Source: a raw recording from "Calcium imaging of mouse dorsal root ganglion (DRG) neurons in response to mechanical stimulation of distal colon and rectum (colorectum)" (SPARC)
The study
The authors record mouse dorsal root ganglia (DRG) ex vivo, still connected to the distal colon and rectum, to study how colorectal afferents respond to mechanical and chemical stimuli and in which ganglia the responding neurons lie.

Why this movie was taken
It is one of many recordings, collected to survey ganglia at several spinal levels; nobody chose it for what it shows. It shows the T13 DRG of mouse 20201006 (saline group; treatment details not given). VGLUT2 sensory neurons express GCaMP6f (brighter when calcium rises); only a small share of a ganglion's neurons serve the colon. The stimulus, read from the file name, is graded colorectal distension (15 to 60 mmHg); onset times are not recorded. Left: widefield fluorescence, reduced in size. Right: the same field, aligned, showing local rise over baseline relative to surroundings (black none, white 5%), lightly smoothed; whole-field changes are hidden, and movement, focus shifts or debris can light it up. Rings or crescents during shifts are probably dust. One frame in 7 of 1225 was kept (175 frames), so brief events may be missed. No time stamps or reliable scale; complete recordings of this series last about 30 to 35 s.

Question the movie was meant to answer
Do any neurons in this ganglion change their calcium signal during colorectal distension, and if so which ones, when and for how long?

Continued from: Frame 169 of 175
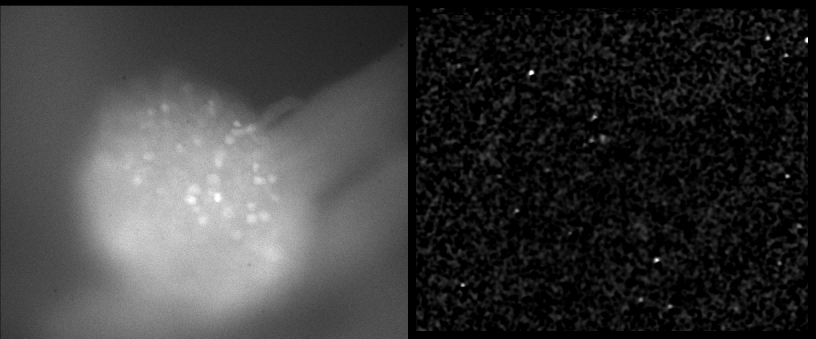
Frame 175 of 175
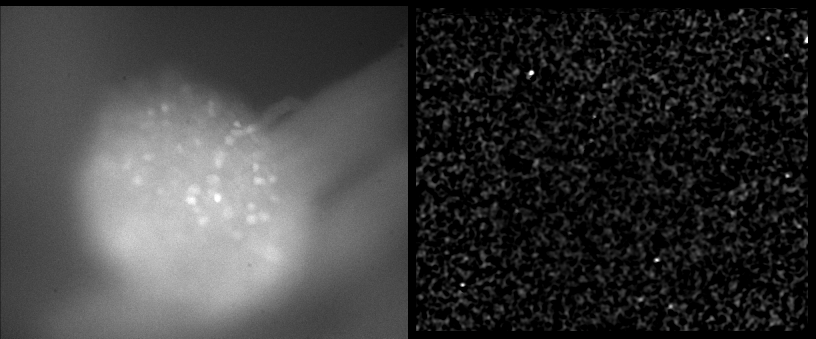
Most of the ganglion's neurons end the recording near baseline. The one soma-sized GCaMP6f rise left, the neuron in the ganglion's middle, stays faint through frame 172, strengthens slightly at 173, weakens at 174 and is lost at 175. A few late spikes could add that little calcium. At 175 noise also rises across the field, so its loss cannot be read as clearance.

Over the whole movie, four neurons make a case for calcium changes. The second neuron is the clearest, with six brief bursts (about 49, 57, 78, 115, 155 and 166), each rising within a few kept frames and gone in under about a second. The middle neuron builds and clears calcium more slowly around 120, 147 and 165. The edge neuron holds a rise for about 13 s, and the third ramps up at about 80 to 96.

The ganglion's four growing displacements (about 9 to 31, 40 to 64, 73 to 96 and 106 to 129) probably mark the distension steps. None of the four neurons rises at each step and falls at each release; two are still active after the last one. So none can be called a colonic afferent, and some firing is probably spontaneous.

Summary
T13 sensory neurons can carry signals from the colon through the splanchnic route (T10 to L1, PMC12401814). When stretch depolarizes an ending, spikes reaching the soma should open calcium channels, and GCaMP6f brightens until pumps and buffers remove the calcium. Times assume about 0.2 s per kept frame.

Most neurons stayed near baseline. The whole ganglion shifted four times, by growing amounts, at about frames 9 to 31, 40 to 64, 73 to 96 and 106 to 129, close to 5 s each. This matches published distension steps of 5 s at 15, 30, 45 and 60 mmHg (PMC6513768), so the movement probably marks the stimulus. An edge neuron gained calcium from about frame 29 to 36, peaked near 79 and was quiet by 103. A second neuron fired six brief bursts, peaking near 49, 57, 78, 115, 155 and 166. A third ramped up from about 80, held to 96 and reached noise by about 102. A middle neuron, about two cell diameters away, rose around 120, 147 and 165. From 106 to 131 many somata brightened with tissue borders, which displacement explains.

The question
Partly. A few neurons changed their calcium during the recording, but none clearly followed distension. The second neuron is the best case: rises of about 2 to 5% within a few kept frames, gone in under about a second, seen well at 78, 115 and 155. One burst began 0.4 s after the third step, but others came mid-step or after the last step. The edge neuron (about 13 s) kept its rise through the second release and was silent in the strongest step. The third (about 4 s) peaked in the third step and fell at its release, when focus also softened, and barely answered the fourth. The middle neuron was most active after the steps ended, each rise lasting 1 to 3 s. The rhythmic slanted site and the mass brightening are not counted. Stimulus times are inferred from movement, not recorded, and small responses at step onsets could be hidden by the shifts.

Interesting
1. The ganglion's own movement may time the stimulus. Another T13 recording and an L5 ganglion from a different mouse moved at the same frames, an L2 ganglion moved in four growing steps, and a shear-flow recording did not. Confidence is high that these are the distension steps, moderate for the pressure of each. A synchronized pressure trace would settle it; anchoring the nerve would show how the pull reaches the ganglion.

2. Several neurons fired without regard to pressure. The second neuron's bursts look alike during and after the steps, which suggests spontaneous firing or afferents from another organ. The edge neuron's slow climb might instead be slow calcium handling. Confidence is moderate for independence from pressure, low for the cause. A longer unstimulated baseline, retrograde labelling from the colon and spike recording would test it.

3. The slanted site brightened about every 8.6 frames (1.7 s, or faster if the sampling hid the true beat) throughout, and a similar beat appears at the same place in the second T13 recording. A thin dark line beside the soma pulses with it, so small rhythmic movement is likelier than pacemaker-like firing. Confidence is moderate. Full-rate recording with the perfusion stopped, and then with spikes blocked, would separate these.

